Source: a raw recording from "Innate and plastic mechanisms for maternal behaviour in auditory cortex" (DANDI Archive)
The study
The authors image calcium in excitatory or inhibitory neurons of the auditory cortex of female mice while playing pure tones, recorded pup distress calls, or calls morphed to be faster or slower. They ask how much of the cortex's sensitivity to pup calls is innate, and how experience with pups and oxytocin shape it.

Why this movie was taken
It is one of many recordings collected to measure how neurons respond to different sounds and sound tempos; it was not chosen for what it shows. Trains of 32 kHz tones at several repetition rates were played to a C57BL/6 female whose pup experience is not described. Sound times are not stored, so changes cannot be matched to individual trains. The single grey panel is in vivo two-photon imaging of a calcium indicator (type not recorded) in excitatory neurons; a cell brightens as calcium rises with firing. The clip lasts 58.62 s (230 frames, about 0.26 s apart), from the middle of a longer recording. A 5-frame running mean (1.3 s) and slight smoothing blur brief events; fine flickering grain is photon noise. Contrast is fixed; motion and bleaching are uncorrected. Scale is not recorded; orientation may be rotated or mirrored.

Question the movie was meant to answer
Do excitatory neurons in this field change in brightness while the tone trains are played, and if so which cells, when and how strongly?

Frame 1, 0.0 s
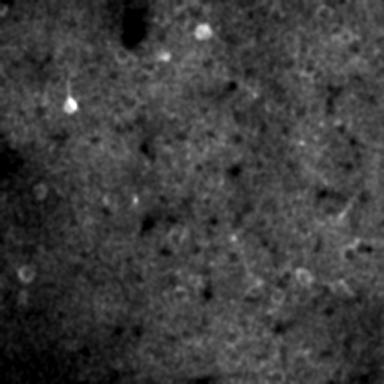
Excitatory neurons of the mouse auditory cortex lie here in a felt of dendrites and axons, the neuropil, whose diffuse indicator signal fills most of the field. When sound-driven input from the thalamus and neighbouring neurons makes a cell spike, calcium enters through voltage-gated channels, the indicator brightens within a fraction of a second, and the signal fades more slowly as calcium is pumped out. The experiment asks which cells are driven by trains of 32 kHz tones at different rates; in other auditory cortex work, inhibition and synaptic depression often leave responses sparse and weaker with repetition.

At this moment most of the population looks quiet. Several cells show only as faint rings, because the indicator fills the cytoplasm and is largely kept out of the nucleus. A few are much brighter: one teardrop-shaped soma sends out a tapering process, probably the apical dendrite of a pyramidal cell, and a rounder soma is filled throughout. They may be firing, but filled nuclei can also mean heavy indicator expression or poor health, and one frame cannot separate these. The large dark gaps are probably blood vessels, and smaller ones unlabelled cell bodies or vessels in cross-section.

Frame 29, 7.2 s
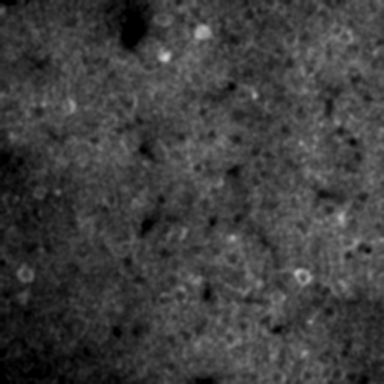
The teardrop-shaped pyramidal cell is recovering from a burst of activity that peaked at or before the clip began. Its soma loses nearly half its brightness over its surroundings within the first 1.3 s, and its apical process fades even sooner; the soma then dims more slowly, until by about 5 s only a faint ring remains. This is the course expected as spiking stops and pumps and exchangers clear calcium from the cytoplasm. The return to a ring with a dark nucleus settles the earlier doubt: this cell was active, not chronically filled. A focus shift alone is unlikely, because nearby somata stay visible.

The rounder filled soma remains bright but also loses about a third of its excess over the neuropil in the first 4 s, so part of its brightness was probably raised calcium rather than heavy expression alone. Its smaller neighbour shows no such decline. One ring-shaped cell on the opposite side of the field brightens steadily over the last 1.5 s, probably a new calcium rise. Most other cells show no clear transient, so activity here is sparse; whether tones drove it cannot be told.

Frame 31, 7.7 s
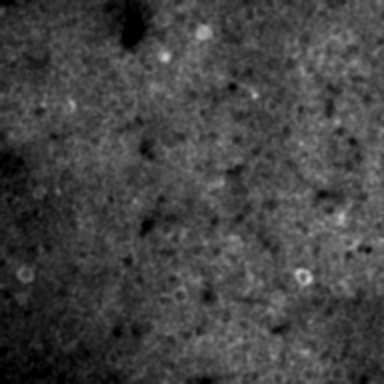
The neuropil across most of the field is brightening together, probably because many axons and dendrites are taking up calcium at once. Its mean signal is level until about 7 s, then climbs by more than six percent by 7.7 s, most strongly on the side away from the large vessel. Neuropil pools many fine processes, so such a rise suggests shared input or an aroused network even when few somata stand out.

The ring-shaped cell that had begun to brighten rises further with it, by about a fifth over its surroundings in this half second, while its nucleus stays dark, as expected if the indicator is excluded from an intact nucleus. Its cytoplasmic calcium is therefore still increasing.

Two small dark gaps partly fill and fine detail softens in these same frames, so a brief tissue movement probably accompanies the rise. Movement blurs detail but would not readily brighten most of the field. The two filled somata remain bright and no other soma shows a clear new transient. Nothing here says whether a tone, movement or spontaneous activity started it.

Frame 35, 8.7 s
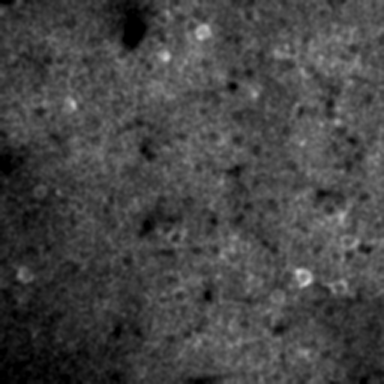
The shared neuropil signal reaches its peak here, so many fine processes in this patch of cortex are probably active together. It stands about ten percent above its usual level at 8.2–8.4 s and has begun to fall by 8.7 s. The bright ring cell follows the same course: its rim climbs to a maximum near 8.2 s and then holds, which fits a burst of spikes that recruits this neuron along with the surrounding network.

Two other somata are just starting to gain. The teardrop-shaped pyramidal cell that faded after the clip began brightens again by about a third, and a neuron well across the field from the large vessel emerges from the neuropil. Both lag the neuropil, as expected if network input comes first and their spiking follows, although the averaging blurs the delay.

The tissue also moves briefly: small dark gaps stay partly filled until about 8.5 s and then clear, and the rounder soma gains a darker centre. The rim and short process of the neuron beside the ring cell, visible by 7.9–8.2 s, could therefore be calcium or a changed cut through the cell.

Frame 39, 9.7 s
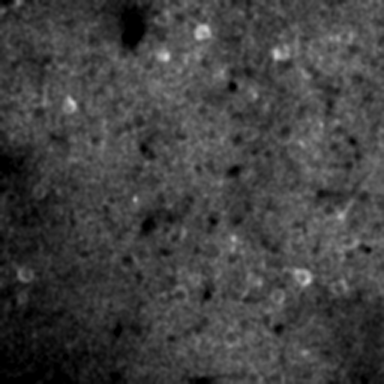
Two well-separated neurons are raising their calcium as the shared neuropil signal subsides. One lies well across the field from the large vessel: its soma is barely above the neuropil at 8.7 s, then doubles its signal over the surroundings to become one of the brightest by 9.5–9.7 s. The gain is lopsided, strongest on one side next to a darker patch, as expected if indicator-rich cytoplasm lies beside the nucleus. The other is the teardrop-shaped pyramidal cell, which refills and gains more than a third over the same second. The spiking could have begun abruptly, since the averaging stretches any onset over about a second.

The neuropil falls by more than half from its recent peak while both somata climb, so they are not simply brightened by the tissue around them. Probably the network event that lit the neuropil drove them past threshold, and the slower somatic signal peaks after it. A small residual movement may alter fine outlines, but a stable ring cell at the far edge keeps its brightness, which favours real activity in both cells. The bright ring cell declines slowly from its peak.

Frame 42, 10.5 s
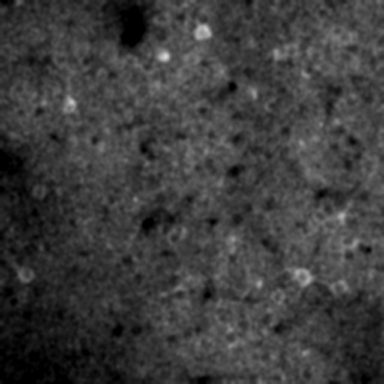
The two neurons that had just brightened are now clearing calcium, each at its own pace. The one across the field from the large vessel loses nearly half its signal between 9.7 and 10.5 s, leaving a modest patch beside the darker presumed nucleus. The teardrop-shaped cell passes its maximum near 10.0 s and is down by only about a tenth. A short burst of spikes followed by clearance would explain both, with fewer spikes or faster removal in the first cell. Its fall is about as quick as its rise, but the averaging slows any rapid onset, so that symmetry does not count strongly against calcium.

The neuropil returns to its usual level by about 10.3 s and dips slightly below it, so the network event is over before these cells have recovered. The bright ring cell also loses signal slowly, as expected from clearance. The two bright somata near the vessel do not fade with them, which argues against a loss of focus. No further soma shows a convincing new calcium rise.

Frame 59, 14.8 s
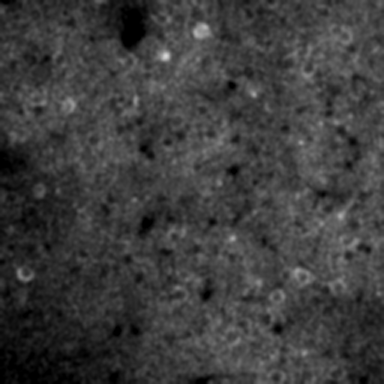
A thin neuronal structure not far from the large vessel, either a short dendrite or the edge of a soma, probably undergoes a brief calcium rise. It is nearly invisible at 12.0 s, jumps within about half a second to be among the brightest objects by 12.8 s, holds until 13.6 s, then drops and leaves a faint streak that persists to the end of the interval. A faint arc and darker patch beside it hint at a soma rim around a nucleus. Spikes, or a local dendritic event, followed by calcium clearance would fit, since the nearby filled soma barely changes. Something at the field margin beside the vessel brightens and fades over the same frames, so shared drive or a brief movement both remain possible.

Elsewhere the tissue pattern is steady and the neuropil recovers from its slight dip after the earlier network event. The ring cell that rose with that event keeps fading and reaches about half its peak signal by 14.8 s, which is slow clearance. No population-wide response appears, and nothing links the new transient to a tone.

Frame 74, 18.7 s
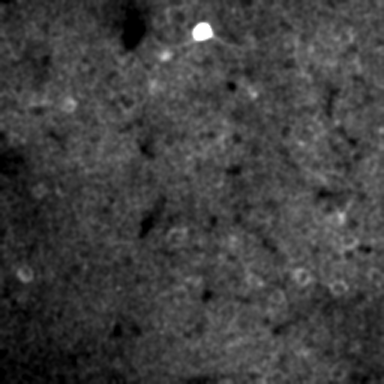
The rounder neuron near the large vessel fires what is probably an intense burst, giving the strongest calcium rise so far. It stays close to its earlier brightness through 17.4 s, then by 17.9 s its whole soma has jumped to the top of the display range, where it remains at 18.7 s, so its true peak and any early decay are hidden. Two thin processes, probably dendrites, now stand out from opposite sides of the soma. Calcium entering them as spikes spread back from the soma would explain this, though synaptic input may contribute.

Depth movement is an unlikely cause, because the pattern of cells and small vessels around it holds steady and the smaller bright neighbour barely changes. The cell's large reserve also argues against my earlier idea of chronically high, near-saturating calcium. The neuropil rises by only two to three percent over the last second, and no other soma jumps with it, so the burst itself is one cell's event, and its link to a tone remains unknown.

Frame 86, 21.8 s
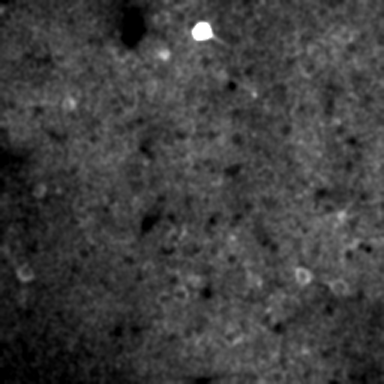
The strongly active neuron near the large vessel probably fires again before its first calcium load has cleared. The clipped part of its soma shrinks until 19.7–20.0 s, then grows beyond its earlier size by 21.2 s. Its dendritic arbor follows: the fine processes seen earlier fade by 19.2–19.7 s, then from 20.2 to 21.2 s a long dendrite emerges, branches, and curves past a small dark gap to a bright spot that was already visible. Renewed spikes spreading back from the soma would explain soma and dendrite rising together. By 21.8 s only a proximal stub and the spot remain, as thin dendrites clear calcium sooner.

The network around it is mildly active too. The neuropil stands about three percent above its usual level at 19.2–20.5 s, more on the vessel's side, and the teardrop-shaped cell rises by about a third to a peak at 19.5 s, then fades. The bright ring cell also climbs over the last two seconds, and a small soma with a process near the far margin brightens at 19.7–20.7 s. The smaller neighbour stays level. These responses are weaker than the burst but shared, so some common input is likely.

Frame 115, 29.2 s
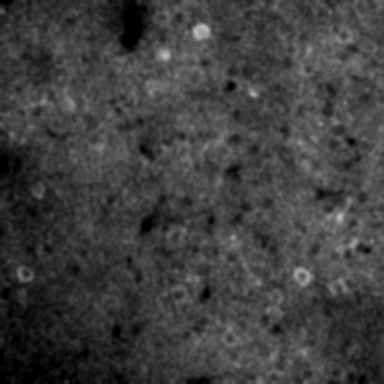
The strongly active neuron near the large vessel is now recovering, as expected when intense firing stops or slows and pumps and exchangers clear its calcium. Its proximal dendrite fades first, almost gone by 24.3 s. The clipped core of the soma shrinks by 25.6 s, breaks up by 26.6 s, and by 29.2 s the whole cell is a moderately bright disc with a rim visible again, much as before its jump. The steady decline, with the smaller neighbour far less changed, argues for clearance rather than defocus. Staying near the display limit for about 8 s is long for one brief burst, so prolonged or repeated firing, or a very large load held by calcium buffers including the indicator, probably sustained it.

The bright ring cell has its own slow transient: its rim gains about two thirds over its surroundings between 24.1 and 26.8 s and is fading by 28 s. A small process beside it brightens abruptly at 25–26 s, vanishes, and does so again at 27.5–28.6 s. Repeated fast onsets in the same place, while nearby structures hold steady, fit brief calcium entry into a dendrite or bouton better than depth movement. No other soma responds convincingly.

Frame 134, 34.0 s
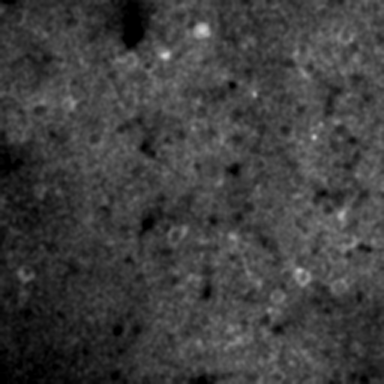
The population is mostly quiet over these five seconds, and no soma shows a strong new calcium rise. The strongly active neuron near the large vessel has stopped declining and holds a moderate brightness like that before its jump, so clearance has probably brought its calcium back to its own resting level. That level still outshines most cells, because of heavier expression, ongoing low-rate firing or both. The bright ring cell dips by 30.7 s and partly recovers by 32.3 s, and the small process beside it brightens briefly once more at 30.0–30.7 s.

The clearest local change is in the neuropil: one small spot stands out at 31.7–32.5 s, then a second beside it appears abruptly at 33.0 s and is brightest at 34.0 s. These may be boutons or thin dendrites taking up calcium. An oblique process drifting through focus would also light up in sequence, but the surrounding pattern of cells and gaps stays the same, which favours calcium for the second, stronger spot.

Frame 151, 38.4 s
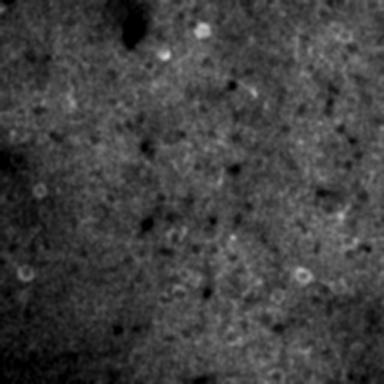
The population stays mostly quiet. The recently active neuron near the large vessel and its smaller neighbour hold steady, so the active cell has probably stayed at its own resting calcium without another strong burst. The bright ring cell gains about half again over its surroundings between 35 and 37.4 s and stays raised, probably a modest, slow calcium rise, and by 38.4 s the neuropil is just beginning to brighten.

The brighter neuropil spot does not vanish at once: it keeps about two thirds of its excess signal at 34.8 s and fades over the next second. A quick rise followed by this slower fall is what calcium clearance would give in a bouton or thin dendrite, so uptake is likelier than a process drifting through focus.

From about 36.9 s, a short curved process lengthens from the bright spot toward the small dark gap, probably part of the dendrite seen at 20–21 s. It returns without any rise in the soma, so a slight change of focus or local dendritic calcium could reveal it.

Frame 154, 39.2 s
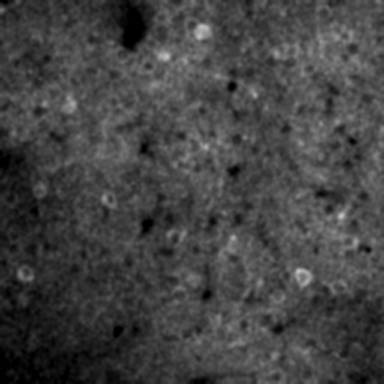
Several separate neurons begin calcium rises together as the neuropil brightens, so this patch of cortex is probably entering another shared network event. Mean neuropil signal climbs from nearly three to almost seven percent above its usual level within this second, most strongly on the large vessel's side. The teardrop-shaped pyramidal cell there, the one that was bright when the clip began, gains nearly half over its surroundings. The neuron across the field that fired at 9–10 s starts to emerge again, and a mid-field neuron, hidden at 38.4 s, shows a partial rim at 38.9 s and a clear ring around a dark nucleus by 39.2 s. The bright ring cell strengthens as well.

The plane also shifts slightly: some stable cells near the field's edge soften and others sharpen, and the curved process beside the bright spot fades. Focus may therefore help the mid-field cell appear, but it would hardly brighten the whole neuropil and repeat the earlier pairing of the same two neurons. The once strongly active neuron stays near its earlier brightness, so it does not join.

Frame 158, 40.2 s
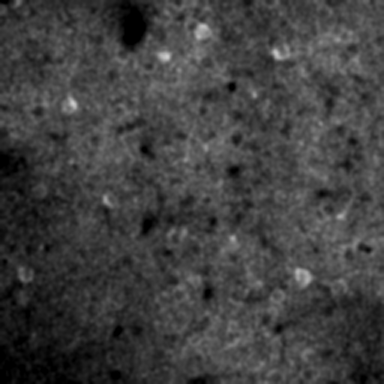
Three neurons carry calcium rises through the shared event, and their signals peak just after the neuropil's. The neuropil is brightest at 39.4 s and falls by more than half by 40.2 s. The teardrop-shaped cell on the large vessel's side and the mid-field ring cell peak at about 39.9 s, and the neuron across the field, at about the filled somata's level, becomes a strong crescent around a dark nucleus and stays near its maximum from 39.7 to 40.2 s. Network input lighting the neuropil first, and spikes then loading the somata, would give this order.

The teardrop cell and the neuron across the field did the same at 9–10 s, also just after a neuropil peak. Such repetition makes chance focus a poor explanation for them. The mid-field cell is less certain, because the plane is moving slightly: an edge cell dims and the mid-field ring starts to narrow to one bright side. A straight process, probably a dendrite, also stands out nearby. The strongly active neuron and its smaller neighbour do not rise with them, and none of this can yet be tied to a tone.

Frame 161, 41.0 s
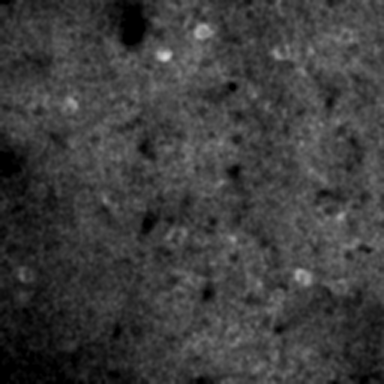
The shared event ends and the recruited neurons lose their signal together. The neuron across the field and the mid-field ring cell each lose nearly half their excess brightness between 40.2 and 41.0 s, and the teardrop-shaped cell on the large vessel's side loses more than a quarter, while the neuropil drops slightly below its usual level. Short bursts followed by calcium clearance would explain these falls, and each cell keeps part of its signal after the neuropil has already gone.

A slight depth shift also contributes. Over these frames a stable ring cell at the far edge and the bright spot beyond the small dark gap each dim by about a fifth to a third, several small spots and the straight dendrite-like process fade, and the smaller filled soma looks slightly fuller. That makes the rate of decay unreliable here, but it does not undo the case for firing, since the far neuron and the teardrop cell brightened together once before. The once strongly active neuron changes little, and no new soma responds convincingly.

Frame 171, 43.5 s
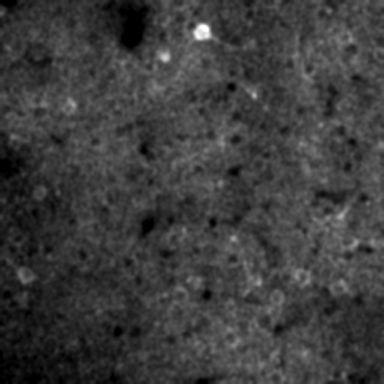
The rounder neuron near the large vessel fires what is probably a second intense burst, about 26 s after its first jump. Its soma changes little through 43.0 s, then by 43.5 s it has filled and reached the top of the display range, so the true peak is again hidden. A thin dendrite now leaves it toward the small dark gap, as expected if spikes spreading back from the soma open calcium channels there. The smaller neighbour does not rise with it, which argues against focus as the cause. Recurrence marks it as a repeatedly active cell, though two events cannot tie it to the tones.

The plane settles back by about 42 s: the far-edge ring cell regains its brightness, and the bright spot beyond the gap strengthens from then, before the soma jumps. The mid-field ring cell keeps fading until about 43.3 s, after the tissue has settled, which fits calcium clearance. The bright ring cell likewise falls to about half its signal and becomes a thin, broken rim, so its calcium is probably also dropping.

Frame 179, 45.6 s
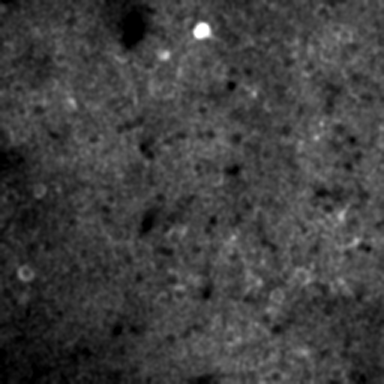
The strongly active neuron near the large vessel reaches the height of its second calcium rise and is already starting to recover. Patches of its soma were still below the display limit at 43.5 s; by 43.8–44.5 s nearly all of it is clipped, and by 45.6 s the clipped core has shrunk by about a third. Firing probably slows or stops after about 44.5 s, leaving pumps and exchangers to clear the load. The smaller neighbour stays nearly steady, so the event remains confined to this cell.

Its dendrite is visible toward the small dark gap until about 44.5 s, then shrinks to a short stub. The process beyond the gap lengthens past its bright spot at 43.8 s and fades more slowly. Thin dendrites often clear calcium sooner than the soma, because of their larger surface for their volume, and that could explain the early loss.

In the neuropil, the compact spot that flashed near 34 s brightens again from about 45.1 s. Recurrence at one place, in otherwise steady tissue, suggests a bouton or thin dendrite taking up calcium.

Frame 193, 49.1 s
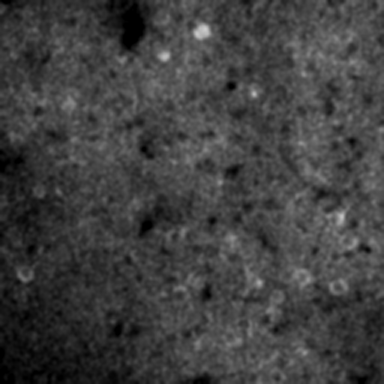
A pyramidal-shaped neuron in the group of ring-shaped cells far from the large vessel probably fires a short burst. Its soma is faint at 46.1 s, bright by 46.8 s and strongest near 47.4 s, then fades close to its starting level by 49.1 s. A tapering process, probably its apical dendrite, brightens and fades with it, as expected if spikes spread back from the soma and open calcium channels along the way. Rise and main fall each take about a second, which is near the averaging limit, so few spikes and quick clearance are likely. The steady neighbouring rings favour calcium over focus, and this is one of the clearer transients in the clip.

The strongly active neuron near the large vessel is recovering from its second burst. Its clipped core is reduced to traces by 46.6 s, only about 3 s after it formed, and the soma keeps dimming to 49.1 s. That is sooner than the roughly 8 s after its first burst, so this calcium load was probably smaller or firing stopped earlier. Its smaller neighbour does not fade in step, which supports clearance.

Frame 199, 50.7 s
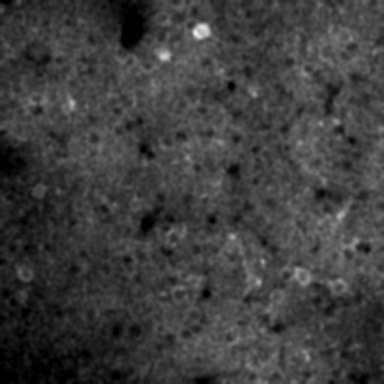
The neuropil brightens again as a whole, probably a weaker version of the shared network events seen before. Its mean signal peaks about five percent above its usual level at 49.7 s and is back by 50.7 s. The bright ring cell gains about a third, while the teardrop-shaped cell shows no clear transient. The neuron across the field that fired in the earlier events shows only a slight gain, so this event recruits few somata.

The strongly active neuron near the large vessel stops fading and brightens by about a tenth between 49.7 and 50.7 s. Its rim gains most, but its centre rises as well, so a modest calcium increase is likelier than a changed cut through the cell; its smaller neighbour stays near its usual level.

Among the distant ring cells, a thin dendrite-like process shows more clearly between the small bright soma of the pyramidal cell that fired at about 47 s and another bright spot. The soma does not brighten with it, so local dendritic calcium or slight focus change could account for this. It does not weaken the earlier burst, when soma and process rose and fell together.

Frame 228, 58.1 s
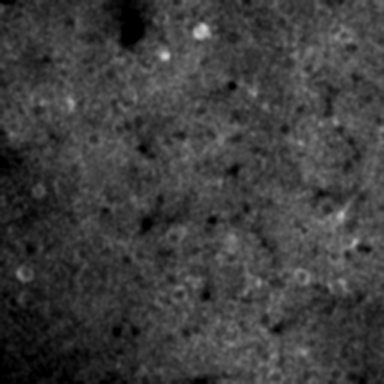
The rounder neuron near the large vessel fires what is probably a third intense burst, only about 8 s after its second began. Having brightened slightly from 50 s, perhaps with a few early spikes, it jumps at 51.5 s and by 52.0 s calcium has filled the soma to the display limit. The clipped area is already smaller at 53.2 s, is almost gone by 55 s, and by 56.8–58.1 s the cell is again a moderately bright disc, as expected from clearance. The smaller neighbour does not rise with it, so focus is an unlikely cause. The neuron across the field that joined the earlier network events shows a weak rise at 51.2–52.2 s, about a quarter of its former size.

In the neuropil across the field, the compact spot that brightened near 34 and 46 s flashes most strongly, rising at 54.5 s, peaking near 55.6 s and fading by 56.8 s, while nearby spots change little. A bouton or a dendrite cut in cross-section probably takes up calcium there repeatedly.

A small soma and attached process near the field margin emerge at 53 s and largely fade by 54.3 s. They also brightened at 20 s, so brief firing is plausible. No population response appears.

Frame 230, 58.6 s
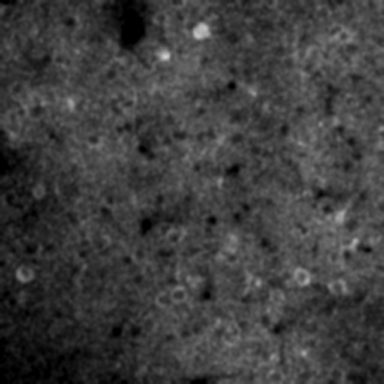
The population ends the clip quiet, with no soma showing a secure new calcium rise. The repeatedly active neuron near the large vessel holds a moderate, more evenly filled brightness, so clearance after its third burst has probably brought it close to its own resting level. Its smaller neighbour is again nearly unchanged. The bright ring cell gains modestly in the last half second, so a small calcium rise there cannot be excluded, although this is shorter than the averaging window. Small changes in faint outlines here are no larger than noise would give.

Over the clip, two kinds of activity appeared. One neuron fired three large bursts, irregularly spaced, and a distant pyramidal cell and a thin structure each fired once. Separately, the neuropil brightened as a whole at about 8, 39 and 50 s, and weakly near 20 s. The teardrop-shaped cell joined the first two of these and the weak one, and the neuron across the field joined the first two, each just after the neuropil peak. Such shared events could be sound-driven or reflect arousal or movement; without tone times, this movie cannot tell.

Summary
Excitatory neurons turn spikes into calcium entry, which brightens the indicator, and pumps and exchangers then clear the calcium more slowly. Two kinds of activity appear here. First, the neuropil brightened as a whole, by about ten percent at 8.2–8.4 s, seven at 39.4 s and five at 49.7 s, and about three near 19.5 s. The teardrop-shaped pyramidal cell, which faded from an earlier burst by about 5 s, rose again at about 10, 19.5 and 40 s. A neuron across the field from the large vessel rose at 9.7 and 40 s, and a mid-field ring cell at 39.9 s. Second, single cells fired alone. The rounder neuron near the large vessel probably fired three intense bursts, reaching the display limit at about 17.9, 43.5 and 51.5–52 s and returning near its earlier brightness by about 29, 49 and 57–58 s. A thin structure rose at 12.5–13.8 s and a distant pyramidal cell at 46.5–48 s. The focal plane was steady overall, with slight shifts near 8–9 and 39–42 s.

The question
The movie answers this partly. A few excitatory neurons clearly change brightness, and the neuropil does so as a population. The rounder neuron changes most, as the frames at 34.0 and 43.5 s show, but its burst times are irregular. The neuropil peaks fall near multiples of about 10 s; folding the neuropil trace at 10.2 s accounts for about half its variance. In a recording of this mouse with 11 kHz trains the neuropil also repeats at about 10 s, and with pure tones at about 5 s, while two other mice show no such rhythm. This suggests that sounds help drive the shared events, but it is indirect: tone times are not stored, few cycles are seen, and arousal or movement could follow the same schedule. Dependence on train rate cannot be judged. Strength can only be ranked, because the display clips the largest rises, and onsets are blurred by about a second. Quiet cells may also have responded too weakly, or from outside the focal plane.

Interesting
1. Neuropil and a few somata rise together at roughly ten-second multiples, the somata peaking about half a second to two seconds after the neuropil. This could be a sound-evoked response, an arousal response to each train, or brain movement. I am confident of the brightening, moderately so of a link to sound. Tone times, silent trials, pupil and movement tracking, and a calcium-insensitive second fluorophore would separate these.

2. The rounder neuron stayed near the display limit for about 8 s after its first jump, helped by a probable renewed burst at 20–21 s that also lit its dendrite, but for only 3–4 s after its second and third. It may fire spontaneous bursts, prefer certain trains, or be overloaded with indicator. In another study, prolonged sound-evoked bursts occurred in few auditory cortex cells and largely after training (PMC7459331). I am fairly sure of the bursts, not of their cause. Unclipped traces and targeted electrical recording would help.

3. The smaller neighbour stayed bright, varying by no more than about a quarter and never jumping with those bursts. It may express more indicator, be unhealthy, or be a bright process cut across; nuclear build-up of some indicators accompanies cell damage (PMC5904127). I am confident it did not burst, unsure why it is bright. A depth stack, a structural marker and repeat imaging days later would help.

